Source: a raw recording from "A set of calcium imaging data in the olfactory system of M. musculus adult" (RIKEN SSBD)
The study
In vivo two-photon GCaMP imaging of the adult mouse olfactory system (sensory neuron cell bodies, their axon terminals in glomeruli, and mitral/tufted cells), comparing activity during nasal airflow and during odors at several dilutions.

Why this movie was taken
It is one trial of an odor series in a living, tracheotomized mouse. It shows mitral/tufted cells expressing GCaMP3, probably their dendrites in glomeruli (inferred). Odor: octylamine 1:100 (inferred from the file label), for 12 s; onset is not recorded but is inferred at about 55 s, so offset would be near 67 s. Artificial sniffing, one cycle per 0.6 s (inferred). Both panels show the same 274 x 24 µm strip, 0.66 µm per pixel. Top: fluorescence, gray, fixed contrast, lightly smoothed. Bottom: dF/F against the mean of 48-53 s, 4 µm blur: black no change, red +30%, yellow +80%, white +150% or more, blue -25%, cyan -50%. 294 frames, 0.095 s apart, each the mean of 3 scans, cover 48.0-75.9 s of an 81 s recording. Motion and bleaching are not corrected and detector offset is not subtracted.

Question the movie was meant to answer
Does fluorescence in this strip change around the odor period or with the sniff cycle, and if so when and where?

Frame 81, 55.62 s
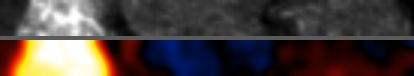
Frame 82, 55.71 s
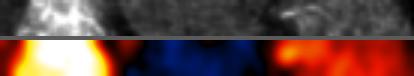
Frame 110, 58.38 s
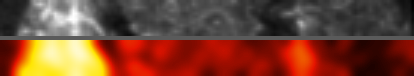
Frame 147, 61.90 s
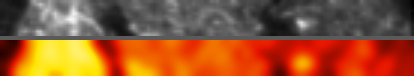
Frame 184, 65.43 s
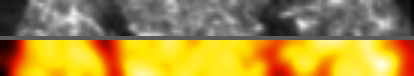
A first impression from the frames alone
Third glomerulus fires, falls nearly silent, then recovers while odor is presumably constant. The dendrites peak near +125% at 56.1 s, fall to about +10-15% from 57.9 to 60.8 s, and climb back to about +80% by 65.4 s, while the first glomerulus stays strongly active. The notes report the same course in three repeat trials. Simple receptor adaptation predicts a decline that does not reverse. Transient inhibition of the output cells would fit. An idea not yet raised is depolarization block: sensory neurons driven too hard stop spiking until adaptation or lower odor concentration brings them back into their firing range. That would also fit the strong activity after odor offset. The later onset of this glomerulus (about 0.35 s after the first) counts somewhat against it having the most sensitive input. The cause is inference.

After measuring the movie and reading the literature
Glomerulus fires, goes quiet, then recovers mid-odor
In four of four repeats in one imaged field, one cluster of mouse smell-relay dendrites responded strongly to the first sniffs of an odor, went almost silent for about three seconds, returned while the odor was presumably still on, and stayed strong after the odor should have ended; the cause is untested.

What cannot be tested comes first. There is no weaker dilution, blank, odor record, sensory-terminal movie or drug experiment here, so nothing below establishes a mechanism.

What is seen is firm but narrow: one glomerulus in one field, four of four trials. Mitral/tufted dendrites in glomerulus 3 respond 0.3-0.4 s after glomerulus 1, peak, collapse with a time constant of about 0.75-1.1 s, stay near the floor at about 58-60.8 s and regain half their late level at 62.5-62.9 s. Sniff modulation falls in main from 19% of baseline to 2%, then grows to 23%, and to 33% after inferred offset, while glomerulus 1 keeps following the sniffs. The trough signal is near that outside the glomeruli, so "nearly silent" is fair and suppression below baseline is not shown.

Could processing create it? Each frame averages 3 scans (0.095 s), too brief to create a 3 s gap. Light smoothing cannot do so either, and the measurements use the gray panel rather than the clipped color display. Amplitudes do depend on display black level. There are no repeated frames or saturated pixels in glomerulus 3, and motion is at most 1.25 px. The strip covers only 24 um at one depth, so silence elsewhere in the glomerulus is unknown.

Simple adaptation does not predict the return. Output inhibition and sensory-neuron depolarization block both remain possible. Glomerulus 3 is strongest after offset, with a later sniff phase relative to glomerulus 1 (four of four), which fits a better response at weaker drive under either mechanism. Glomerulus 2 recovers before glomerulus 3 in four of four, but its onset dip exceeds 2 SD in only two of four, not in main. Glomerulus 1, the visible candidate inhibitor, stays high throughout the recovery.

A small spot at the edge of glomerulus 3 is active and sniff-locked during the gap. I first took it as a spared cell, evidence that sensory input continued. A further test went against this: it adds nothing beyond its surroundings in the first response, and during the gap it follows glomerulus 2 better than glomerulus 3 in four of four. Its later phase fits glomerulus 3 in three of four after local subtraction. Its identity is open.

The nearest opened paper reports non-monotonic mitral/tufted glomeruli as common and explains them by inhibition (PMC11908152); what is left is the silence and recovery within one exposure. Glutamate imaging suggests that suppressed output usually has suppressed input (PMC8059884), and silencing after a burst is known in OMP-null receptor neurons (PMC7198493). I put inhibition at 45% and sensory block at 35%. The source paper was not read, and searching was cut short.

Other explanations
1. Depolarization block of sensory neurons (about 35%). FOR: first-sniff response, silence, recovery, strong post-offset response; one event explains all. Silencing after a burst exists in mouse receptor neurons, but clearly in OMP knockouts, while heterozygous neurons kept firing (PMC7198493); whether these mice lack an OMP allele is unknown. AGAINST: G3 starts 0.28-0.38 s after G1, weak evidence against its having the most sensitive input; offset brings a dip first, though all three glomeruli dip and a flow disturbance could cause it. Not excluded.
2. Recruitment of different G3 cells, tufted then mitral (about 10%). FOR: sister cells differ (PMC5890244). AGAINST: the maps at peak, late and post show largely the same branches by eye.
3. Odor concentration dips at 57-61 s (about 4%). AGAINST: G1 sniff modulation is steady in main; a saturated G1 could hide a dip.
4. Simple receptor adaptation (about 4%): does not predict recovery.
5. Motion, focus, saturation, bleaching, display or averaging (about 2%): see checks in checks.
A steadily falling concentration, with residual amine after offset, could drive the change under the best explanation or rival 1 and is not exclusive. FOR: G1 declines slowly and all glomeruli remain active over 8 s after inferred offset. No odor record exists to test it.

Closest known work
NEAREST, PMC11908152 (opened): awake mouse mitral/tufted glomeruli, nearly half increasing-then-decreasing with concentration, modelled by intra- and interglomerular inhibition. Same: non-monotonic output. Differs: amplitude across concentrations; model omits temporal dynamics. Left as new: near-silence and recovery within one 12 s exposure, in one glomerulus, 4 of 4 trials.
PMC8059884 (opened): glutamate onto mitral/tufted dendrites; adapting, facilitating and biphasic glomeruli, stronger adaptation at high concentration; suppressed calcium nearly always with suppressed glutamate. Differs: 2-4 s presentations; no silence-and-recovery in the passages read.
PMC7198493 (opened): OMP-null receptor neurons burst then fall silent; after a puff, 1.7 s increase then 4.7 s suppression. Differs: knockout, single receptor neurons.
PMC5890244 (opened): sister cells of one glomerulus respond diversely. 
PMC6397952 (opened): some mitral/tufted cells signal concentration decreases, relevant to offset.
PMC3610170 (opened): sniff-linked glomerular GCaMP2 signals; nothing matching in the passages read.
PMC4585128 (abstract only): habituation attributed to reduced peripheral input.
A paper on depolarization block in olfactory sensory neurons is recalled from memory; a check did not find it.

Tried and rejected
Spared cell inside a silent glomerulus: my first reading, now withdrawn as evidence. The spot has no excess over adjacent G3 in the first response (4 of 4), correlates better with G2 than G3 in the trough (4 of 4), and after local subtraction its correlation with G3 is -0.25 to 0.37 in the trough. It is nevertheless a real local source there (sharp peak; sniff amplitude 34-44 against at most 5.6-11.5 at other frequencies).
G2 onset suppression as firm proof of inhibition: rejected, beyond 2 SD in 2 of 4.
Suppression of G3 below baseline: not shown.
Link between G1 strength and G3 recovery: half-recovery spans only 62.5-62.9 s in four trials, too little to test.
Unlisted movie: refused. Three searches not run, limit reached, so the novelty judgement is incomplete.

